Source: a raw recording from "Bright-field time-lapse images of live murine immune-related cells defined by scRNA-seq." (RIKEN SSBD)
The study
Single live mouse cells were filmed in bright field, then isolated by an automated cell picker and profiled by single-cell RNA sequencing, which gave each cell its type. One set covers three cell lines (T cell, leukemia, hematopoietic progenitor), the other primary blood CD4+ T, CD8+ T and B cells.

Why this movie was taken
It is one of many recordings pairing a cell's appearance over time with its sequencing-based type; it was not chosen for a particular event and may be uneventful. This cell was assigned to the leukemia line; the three lines were apparently imaged as a mixture (inferred from the file name). No treatment, stimulus or control is recorded; medium, temperature and substrate are unknown. Greyscale transmitted light, one focal plane, Nikon Ti2-E, 20x objective; brightness is optical contrast and depends on focus, not a reporter. 30 frames, 1 min apart, 0 to 29 min. The field is a 32 x 32 µm crop, enlarged 4x to 400 x 400 px (0.08 µm per pixel), with fixed contrast and no frames dropped or averaged. The crop appears re-centred on the cell in each frame (inferred), so travel across the dish cannot be read. Any other cell in view is of unknown type.

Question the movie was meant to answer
What do the shape, outline and internal texture of a single cell of this type look like in bright field, and do they change over about half an hour?

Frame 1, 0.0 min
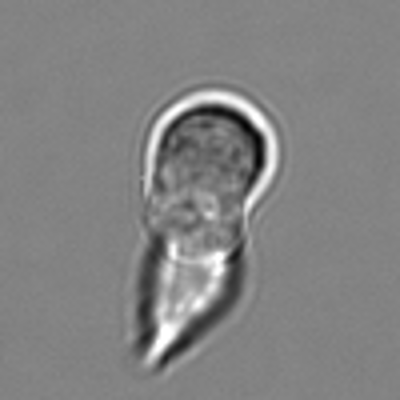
The subject is a single mouse leukemia cell, a blood-lineage line cell that later sequencing identified by its transcripts. In such cells a large nucleus usually fills much of the body, wrapped in a thin layer of cytoplasm with mitochondria and vesicles, under an actin-myosin cortex. Even cortical tension keeps a blood cell round. When actin assembly and myosin contraction are unevenly distributed, or one part sticks to the substrate, the cell elongates and may crawl. The recording asks how stable that form and internal texture are over half an hour, with no known stimulus.

Now the cell is strongly polarised, about 22 µm long, with a rounded body some 10 µm wide tapering to a pointed end. The body probably holds the nucleus, though no nuclear border is clear; small granules, probably organelles, cluster toward its narrower part. The taper resembles a uropod, the contractile rear of a migrating leukocyte, or an adhesive tether, but one frame cannot show direction. Rim contrast reverses between the two ends, suggesting they lie at different heights, perhaps with one end attached and the other raised. A curved line crosses their junction, probably the edge of the rounded body, so a second, overlapping cell is not excluded.

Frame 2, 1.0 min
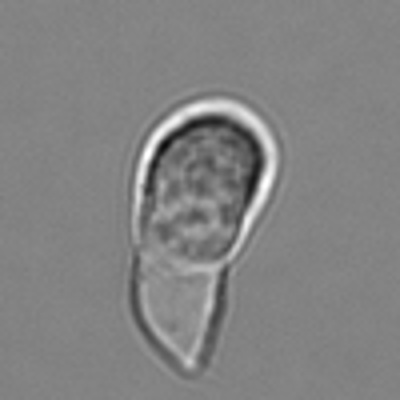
The cell has reshaped its narrow end within a minute, so the cortex there is being actively remodelled while overall polarity and length (about 21–22 µm) hold. The end that had a drawn-out, off-axis tip and strong contrast is now a smooth wedge with a shorter point closer to the body's axis. Its interior is nearly featureless, while the granular texture stays in the body behind a curved boundary. The wedge has probably become thinner and flatter, or filled with an actin meshwork that excludes organelles, as in leukocyte pseudopods; a focus shift could account for some of the lost contrast.

This weakens the uropod reading, since uropods usually hold organelles, and makes a protruding front plausible, though travel cannot be read here. The body has lost its waist on one side and become egg-shaped, probably as cortical tension and cytoplasm redistribute. The continuous outline favours one cell, with the curved line marking the edge of the organelle-rich body.

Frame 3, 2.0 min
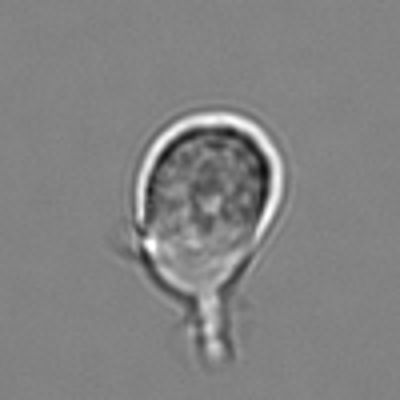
The cell has pulled most of its wedge back into the body within a minute, leaving a stalk about 6 µm long and 2–3 µm wide where the wedge was roughly 7 µm across. The body has become rounder and widened slightly, to about 11 µm, so cytoplasm probably flowed back into it as actomyosin contracted around the wedge. Overall length fell only slightly, to about 20 µm, which would fit a far end still held. The stalk may therefore be an adhesive tether or a contracting uropod, though a freely extending projection cannot be excluded, and re-centring hides whether the tip stayed in place.

This weakens my earlier reading of the wedge as an advancing front. The smooth zone persists as a shallow cap at the stalk's base, and the sharp curved boundary has faded, further favouring a single cell. On one flank, a compact bright spot with a faint outward spike has appeared, possibly a small protrusion or retraction fibre lying partly out of focus.

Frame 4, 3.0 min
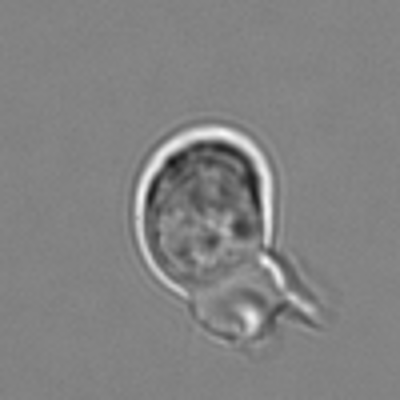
The cell has re-expanded its active end within a minute, replacing the narrow stalk with a smooth lobe about 7 µm wide and a thin projection about 4 µm beyond its side. The lobe is nearly free of granules and carries a curved fold, so it is probably an actin-rich lamella or ruffle that excludes organelles; a bleb, pushed out by pressure where the membrane detaches from the cortex, is also possible. The body has kept about the same width, 10–11 µm, so the lobe need not have drawn much cytoplasm from it and probably contains little volume.

The projection may be the old stalk swung aside or a new protrusion; one-minute sampling cannot tell. In neutrophil-like HL-60 leukemia cells a whole pseudopod, from appearance to loss, lasts about 60 s (PMC5614560). This weakens my fixed-tether reading and revives a protrusive front, since the same end has now spread, collapsed and spread again. The opposite pole has stayed smooth and rounded, so polarity persists. The flank spike is gone, so it was short-lived or left focus. Rearranged dark spots in the body suggest organelles shifted or the focal plane changed.

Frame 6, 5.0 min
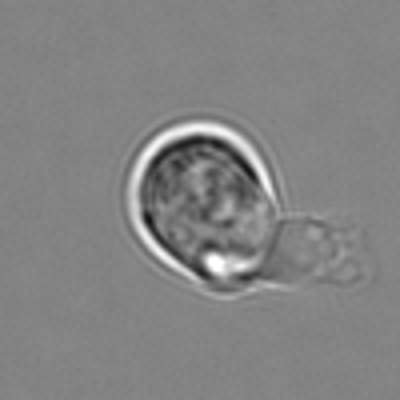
The cell has turned its active end round by about 30° and now holds out a thin sheet from it, reaching about 8 µm from the body and 5 µm wide. Between 3 and 4 min two dark spots in the body, probably organelles or nuclear detail, swung round together through nearly 30° at almost unchanged distances from the rim, and the smooth lobe shifted in the same sense. The whole body therefore rotated, carrying its protrusive end with it, as a weakly held cell can; the site of protrusion need not have moved over the cortex.

At 4 min the thin projection was no longer visible, and the lobe had become a broad cap with faint, blurred folds beyond it. By 5 min those folds had given way to a sharper, low-contrast sheet, so it may have extended, or an existing raised ruffle may have settled into focus. The sheet is probably an actin-driven lamella too thin for large organelles; the small rounded outlines at its far edge could be ruffles, small blebs or vesicles. A strong bright fold and a low bulge near its base may be the retracting remnant of the old lobe. The loss of the projection argues further against a fixed tether. The body is still about 11 µm wide with a smooth opposite pole, so polarity persists.

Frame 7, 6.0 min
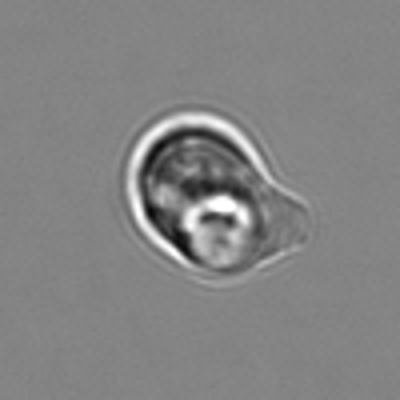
The cell has withdrawn about half of its thin sheet within a minute while building a rounded structure about 6 µm across over or within the adjoining part of the body. The sheet now reaches only about 4 µm as a smooth, blunt wedge, and the small outlines at its far edge are gone. Actin disassembly and myosin contraction probably pulled the sheet in, so any adhesion at its tip was weak or brief.

The bright fold at the flank has become a strong arc lying several micrometres further inward, capping the rounded structure. The retracting-remnant reading I gave that fold now looks wrong, because it enlarged instead of shrinking away. It may be a lobe or ruffle curling over or under the body, with its curved edge refracting light strongly; a closing macropinocytic cup or large vacuole is also possible, and one focal plane cannot separate these. Body texture shifted too, but the opposite pole remains smooth, so polarity persists.

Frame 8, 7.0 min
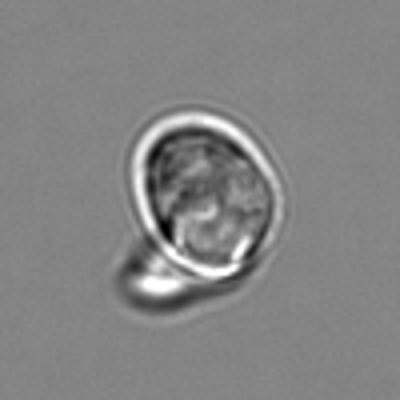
The cell has pulled in its flank sheet completely and now pushes out a lobe on the other side of its active end, reaching about 4 µm past the body, so protrusion has switched sites within a minute. Where the sheet was, the body edge is a smooth curve, which suggests contractile cortex has resealed there. The new lobe is strongly contrasted but blurred, so it is probably thick and out of the focal plane, more like a bleb or raised ruffle than a flat lamella.

The strong arc over the body has broken into a faint crescent and two short bright folds. The rounded structure may have been a lobe that swung out from over or under the body, which would weaken the cup or vacuole reading; still, the remnants outline a similar area, so some of it may persist. A sharp rim separates body from lobe, but the lobe's edge follows round the body, favouring one cell. The opposite pole stays smooth, so polarity holds.

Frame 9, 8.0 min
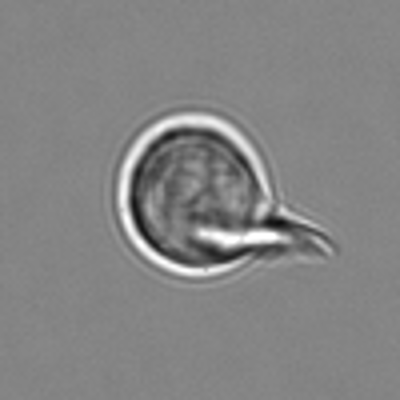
The cell has withdrawn the lobe, or swung it round, and now holds out a tapered projection about 5 µm long and 4 µm wide at its base on the other flank of its active end, roughly where the earlier sheet arose. The body edge where the lobe stood is again a smooth curve, and the body is rounder, about 12 µm across, as expected if cytoplasm returned to it under even cortical tension.

The projection is probably a folded actin-rich sheet: fine curved edges run to its tip, and a bright ridge continues from it well inside the body outline, so it seems rooted over or under the body. The crescent and short folds of the rounded structure are gone, further weakening the vacuole reading and favouring a mobile ruffle. In HL-60 leukemia cells such sheets project freely into the medium and travel across the upper surface (PMC5614560). Such side-switching suggests protrusion sites compete without a stable front. However, a loosely attached cell could also roll, carrying one appendage round, and the shifted body texture would fit that too.

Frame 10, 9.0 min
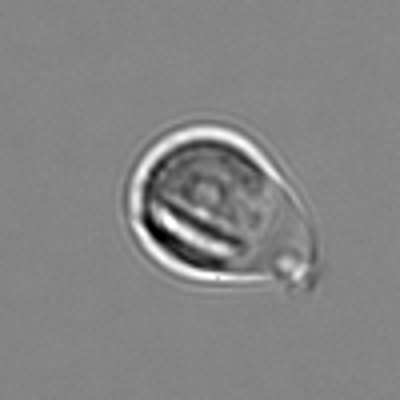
The cell has replaced its narrow, folded projection with a broad smooth wedge that merges into the body, making it a teardrop about 18 µm long and 12 µm wide. The last 5 µm or so is almost free of granules, so the cell has probably rebuilt an actin-rich, organelle-excluding front like those at 1 and 4 min. It may have spread from the projection's base or unfolded from it. Two bright spots, each 1–2 µm across, sit at the tip and could be small blebs, vesicles or the crumpled remains of the projection.

The bright ridge now lies wholly within the body outline as a straight band about 7 µm long, reaching toward the rounded pole. My reading of it as the projection's root is therefore weaker; it may be a membrane fold or groove swept rearward over the surface, an appendage tucked under the body, or a deep internal cleft. A ring about 3 µm across in the body could be a vacuole or a nucleolus, or simply a new focal plane. Rolling remains possible.

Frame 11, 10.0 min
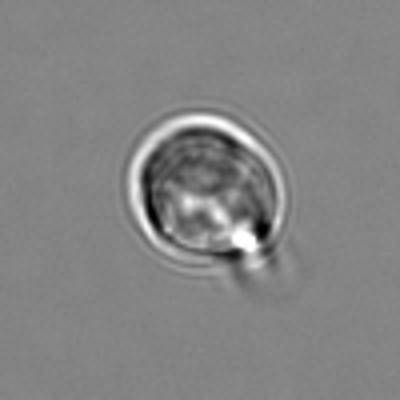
The cell has pulled its broad wedge back into the body within a minute and rounded up to about 12 µm across, as expected if cortical contraction returned the wedge's cytoplasm. Some protrusion probably remains at the same corner. There an intense spot about 2 µm wide sits at the rim, with faint streaks fanning 3–4 µm beyond it. This looks like a crumpled or narrow-necked projection lying out of focus, with its curved base concentrating light; a cluster of small blebs could look similar. The wedge therefore did not become a stable front.

The straight band has gone, leaving irregular bright patches in the same half of the body, so a lasting internal cleft is less likely than a transient surface fold or tucked appendage. The 3 µm ring is also no longer distinct, which leaves its vacuole or nucleolus identity unsupported. Rolling or a focal shift could contribute to both changes. The opposite pole remains smooth, so activity is still confined to one side although the body has lost its elongation.

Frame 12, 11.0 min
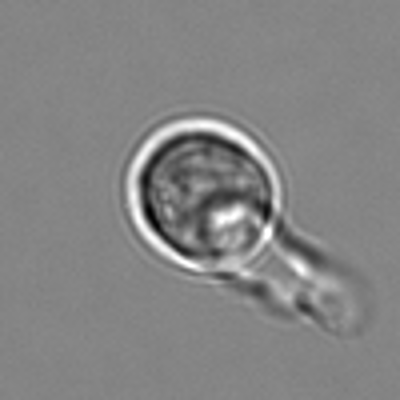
The cell now holds out its longest projection since the opening wedge, reaching about 10 µm from the same corner where the crumpled remnant sat. That supports the view that some protrusion survived there out of focus. The body has stayed round and 11–12 µm wide, so little cytoplasm seems to have left it. The projection is therefore probably a thin, actin-rich sheet that unfolded or swung into focus, although fast new growth in one minute is also possible.

The projection is 6–7 µm wide at its base, nearly free of granules there, and narrows to a blurred, rounded tip with a dark notch. It may be rolled along its edges or pinched near the tip. The body's rim still crosses its base, so the two probably lie at different heights.

Just inside that base, a dark arc and bright patch outline a rounded area about 5 µm across, recalling 6 min. This could be the projection's root beneath the body, or an internal vacuole. The opposite pole remains smooth.

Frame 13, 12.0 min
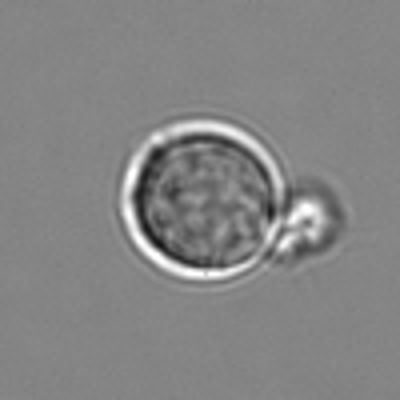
The cell has collapsed its long projection within a minute into a compact knob reaching about 5 µm from the body, half its previous reach. The knob is strongly refracting, with bright curled bands around a small dark centre and a blurred dark margin. The sheet has therefore probably crumpled or curled up out of the focal plane as actomyosin pulled it in, though a swing toward the viewing axis would shorten it similarly. In HL-60 leukemia cells most pseudopods end by collapsing into a tangle (PMC5614560). A cluster of blebs is less likely but possible. The knob joins the body a few micrometres further round the rim, so the root has shifted or the cell has rolled slightly.

The body is now nearly circular and about 1 µm wider, at roughly 12 µm, consistent with even cortical tension and returned cytoplasm. The rounded area inside the projection's base has vanished, leaving evenly mottled texture. This weakens the vacuole reading and favours a root or fold lying over or under the body. Protrusion remains on one side, but the smooth opposite pole now carries a small kink in its rim, where the cortex or its contact with the surface has changed locally.

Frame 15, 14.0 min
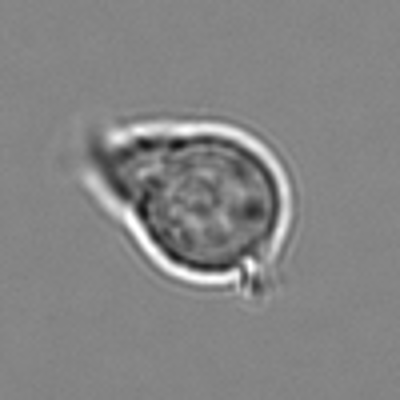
The cell has broken its one-sided pattern: it now pushes a broad wedge about 5 µm out from roughly the side opposite the 12 min knob, while a small refractile tuft has appeared about 150° round the rim from the wedge. At 13 min the knob had given way to a small bud, about 3 µm across, roughly a quarter-turn round the rim, and no tuft was visible at its present site. Faint streaks also lay off the flank where the wedge then appeared, so that protrusion may have started out of focus.

Cortical activity has probably jumped between sites. A simple roll fits poorly: the streaks and wedge share one position, whereas bud and tuft lie almost 150° apart, so one turn cannot carry both. Tumbling out of the plane is still possible. The formerly smooth pole is now protrusive, and separate protrusions coexist on well-separated sides. The tuft could be a small bleb or a crumpled ruffle.

The body, still about 12 µm wide, is drawn into a teardrop, and granular texture extends into the wedge's base. Cytoplasm has thus probably entered it, unlike the earlier clear sheets; its blurred tip suggests it tilts out of the focal plane.

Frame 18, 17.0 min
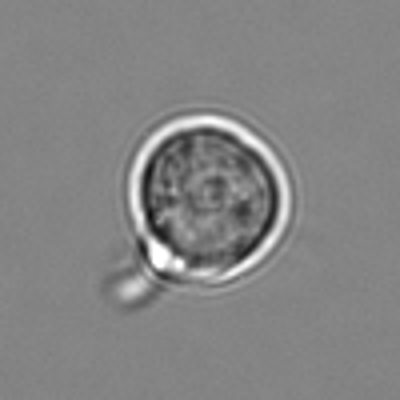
The cell has withdrawn its cytoplasm-filled wedge and rounded up to about 12 µm, while protrusion continues along the far side and moves about a quarter-turn round the rim. By 15 min the wedge was gone, leaving an oval body, probably as cortical contraction drove its contents back. The small tuft had become a narrow, double-edged projection about 4 µm long, perhaps a rolled or edge-on sheet, so it was probably a live protrusion rather than debris.

At 16 min a faint, ragged veil fringed much of that side, suggesting a thin actin-rich ruffle. By 17 min there was only a blurred stub, about 5 µm long, with a strongly refracting base, probably where membrane has gathered or folded.

Meanwhile the body hardly turned: its mottled texture matches from 14 to 15 min and again from 16 to 17 min with no more than about 10° of rotation. That is far less than the quarter-turn made by the protrusions, so shifting cortical activity explains this interval better than rolling; the step from 15 to 16 min cannot be followed this way. A faint central ring could be a nucleolus, or an optical effect of the rounded body.

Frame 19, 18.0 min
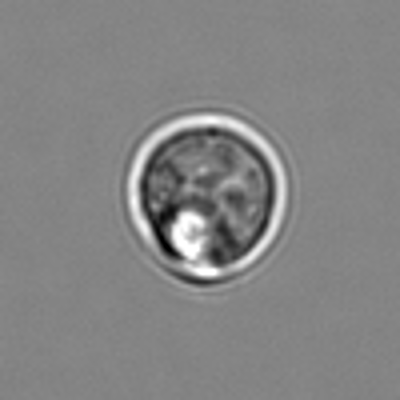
The cell no longer holds any projection beyond its outline and has become almost circular, about 12–13 µm across, as expected if even cortical tension now shapes it. The blurred stub has gone within a minute, while its strongly refracting base has been replaced by a larger, C-shaped patch about 3 by 4 µm, lying 2–3 µm further inward. The projection has therefore probably folded or swung over or under the body rather than being fully resorbed, as seemed likely at 6 min. Membrane gathered by actomyosin contraction, or a closing macropinocytic cup, could look similar. A bright spot and dark crescent at the nearby rim suggest that a low bulge or fold remains there.

Body texture has rearranged and the faint central ring is no longer distinct, which weakens its nucleolus reading, although light refracted through the overlapping fold could hide it. A dark spot on the body's far flank lies within about 15° of its previous position, so any roll in the plane was slight; a tilt out of the plane or a focus shift cannot be excluded.

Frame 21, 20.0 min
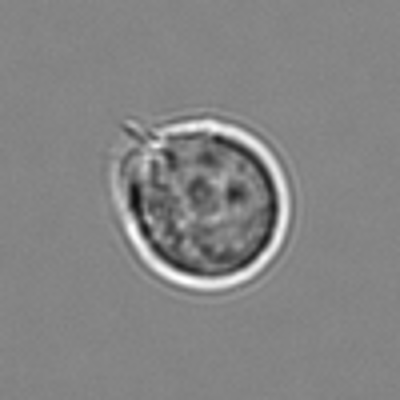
The cell has dissolved the patch over or under its body and now protrudes about a quarter-turn round the rim. At 19 min the compact C-shaped patch had opened into a beaded oval, about 5 by 7 µm and further inward, within a nearly circular outline. By 20 min the oval was gone; instead the cell bears a low, clear bulge about 4–5 µm wide beside a thin spike about 3 µm long. The spread and disappearance fit an actin-rich ruffle unfolding over or under the body. It may have re-emerged at the new site, but separate resorption and new growth is just as possible: in HL-60 leukemia cells sheets do cross the upper surface, yet last only about a minute (PMC5614560). The spike may be a rolled sheet edge or a filopodium.

A dark spot in the body stayed on the same flank throughout, shifting by about 20° or less each minute, and the central ring is distinct again, so the overlying fold probably hid the texture and rolling was limited. Both could be nucleoli, while granules, probably organelles, line the flank next to the bulge. The rapid loss of the oval weakens the vacuole and macropinocytic readings.

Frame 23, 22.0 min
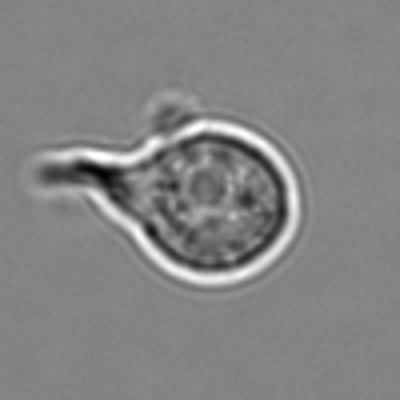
The cell has re-polarised, drawing its body into a cone that ends in a slender projection reaching about 8 µm out and giving a total length of about 21 µm, close to that at the start. At 21 min the low bulge and spike had already given way to a dark, double-edged bar about 7 µm long, lying along the rim and extending just past it. This was probably an actin-rich sheet seen edge-on, which by 22 min either swung outward or grew.

The tapered base suggests that cytoplasm has entered it, or that tension is pulling on the body. A brief adhesion at the tip could do that, but a uropod-like stalk is also possible. A faint, blurred lobe about 4 µm wide on the adjoining flank is probably a second protrusion at another height, so activity is still not confined to one site.

The central disc and the dark spot stay close to their earlier positions, which argues against much rolling. The disc now looks smoother and about 3 µm wide, so a vacuole remains as plausible as a nucleolus.

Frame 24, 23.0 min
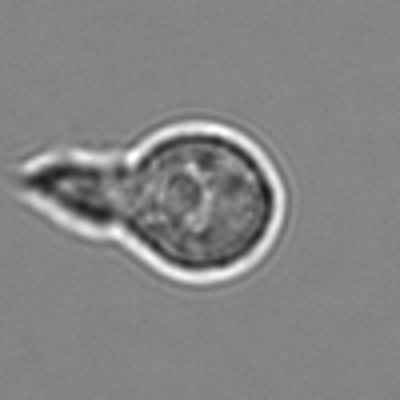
The cell has filled and widened its slender projection within a minute, turning it into a leaf-shaped lobe about 8 µm long and 5–6 µm across, roughly twice its former width. Total length stays near 21 µm, so the change is mainly sideways: cytoplasm probably flowed in, or a rolled or edge-on actin-rich sheet opened out. Granular texture reaches into the neck, which supports some inflow. The persistent pointed tip fits a brief adhesion, but a free lobe could look the same, and the widening weakens the uropod-stalk reading.

The faint flank lobe is gone, either resorbed or merged into the main one, so activity is again concentrated at one end. The body has rounded to about 12 µm, with a sharper shoulder at the neck.

The disc lies slightly nearer the projection, now bordered by a bright curved band about 4–5 µm long, and the far half of the body looks smoother. The band might mark the nuclear edge, which would favour a vacuole beside the nucleus over a nucleolus, but a surface fold or focus shift is equally possible.

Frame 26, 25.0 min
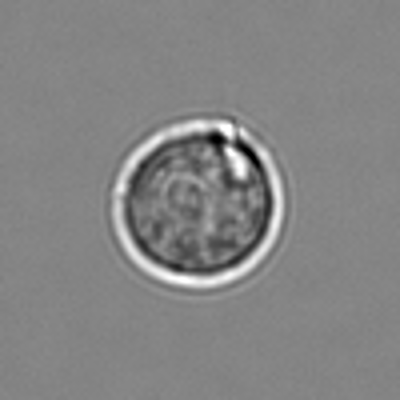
The cell has abandoned its leaf-shaped lobe and started membrane activity on the opposite side. By 24 min the lobe was fully withdrawn, leaving only a blunt corner on a lemon-shaped body about 14 µm long. By 25 min that corner had relaxed and the body was almost circular, 12–13 µm across. Actomyosin contraction probably returned the lobe's cytoplasm quickly, with slower rounding under cortical tension, so any adhesion at its tip had released.

As the lobe went, small refractile spots appeared just inside the far rim. They became an intense patch about 3 µm long, some 40–50° further round, beside a nick in the outline. This is probably a membrane fold or ruffle over or under the body; a deep cleft or closing macropinocytic cup could look similar.

The disc and its curved band kept roughly their positions, though fainter, which argues against rolling and makes a passing surface fold less likely for the band. An internal boundary, perhaps nuclear, fits better but remains unproven.

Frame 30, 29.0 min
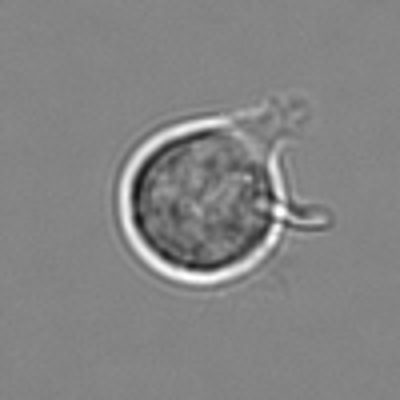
The cell ends the recording by building two protrusions side by side while its body stays about 12–13 µm wide. By 26 min the refractile patch had gone and a faint, ragged veil fringed the nearby flank, which favours a mobile ruffle over a cleft or macropinocytic cup. A narrow, edge-on projection followed at 27 min, then a folded sheet at 28 min. The sheet now reaches about 6 µm with a frayed, low-contrast edge, and the body's bright rim fades at its base, so it has probably thinned and merged more smoothly with the body.

About 60° round the rim, a thin thread seen at 28 min has become a 4 µm finger, perhaps a rolled sheet edge or thick filopodium. Its bright root seems to continue over or under the body.

The curved band was lost by 26 min and the disc by 28 min. Focus change or rolling could explain their loss, so a nuclear boundary is neither confirmed nor excluded. Overall, the body, about 10 µm wide at the start and 12 µm by 12 min, has since kept its size, while its protrusions turn over within minutes, without a lasting front.

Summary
This cell appears to balance a contractile cortex, which rounds the body, against local protrusions, probably driven by actin. At 0 min it was about 22 µm long, with a tapered end that shrank to a stalk by 2 min and re-spread by 3 min. Between 3 and 4 min the body turned nearly 30°, carrying its active end with it. From 5 to 12 min it repeatedly extended and withdrew sheets and lobes, mostly on one side; the longest reached about 10 µm at 11 min and had collapsed to a knob by 12 min. Meanwhile the body rounded and widened from about 10 to 12 µm, then kept that size. At 14 min protrusions coexisted on well-separated sides. The cell was nearly circular at 18 min, re-polarised into a cone at 22–23 min, and had rounded again by 25 min. It ended with a frayed sheet and a finger side by side. Protrusions seldom kept their form for more than a minute or two, and none became a lasting front. Because sampling is as slow as this turnover, one protrusion usually cannot be linked to the next. Adhesion, contraction and cytoplasmic flow are inferred, and re-centring hides any migration.

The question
The movie answers the question clearly for this cell's shape and outline, but only partly for its texture and not at all for its type. The body is rounded and 10–13 µm wide, while the outline changes every minute: elongated at 0 min, wedge-bearing at 6, long-armed at 11, circular at 18 and carrying two protrusions at 29. The interior is mottled and granular, with no clear nuclear border. Its texture can be matched between some neighbouring minutes (14–15, 16–17, 21–22, 23–24), with about 10° of rotation or less; elsewhere organelle movement, overlying folds, rolling and focus cannot be separated in one plane. Three other leukemia-line cells from the dataset also make short-lived sheets and frayed ruffles, although two of them keep a compact knob on one side that this cell lacks. One T-line and one progenitor-line cell were mostly rounder and made few thin sheets. So few cells cannot show which features are typical.

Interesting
1. Protrusion sites switch without a stable front (5–8, 12–14, 23–25 min). The cortex may be excitable, with sites competing, or adhesion may be too weak to stabilise a front. In neutrophil-like HL-60 leukemia cells, thin pseudopod sheets also last about 60 s, project into the medium without touching a surface, and disappear when Arp2/3 is inhibited (PMC5614560), so fast turnover need not mean failed adhesion. I am confident of the turnover, less of the cause. Imaging labelled F-actin and myosin every few seconds on adhesive and non-adhesive substrates, with Arp2/3 or myosin inhibitors, would test this.

2. Strongly refractile arcs and patches appear within the body outline (6, 18, 25 min), then vanish as protrusions change nearby. Ruffles folding over or under the body are likeliest, since HL-60 sheets travel across the upper surface (PMC5614560); macropinocytosis is less likely but open. I am moderately sure. Membrane-labelled z-stacks with fluorescent dextran uptake would distinguish them.

3. Some protrusions look clear (1, 6 min), while others contain granules at their base (14, 23 min). The cell may use both thin actin sheets and cytoplasm-filled lobes or blebs. Lifetime alone cannot separate them, because blebs elsewhere expand in 10–30 s and retract in 1–2 min (PMC4632591). Confidence is low to moderate, because focus matters. Imaging actin, membrane and a cytoplasmic dye together would test it.

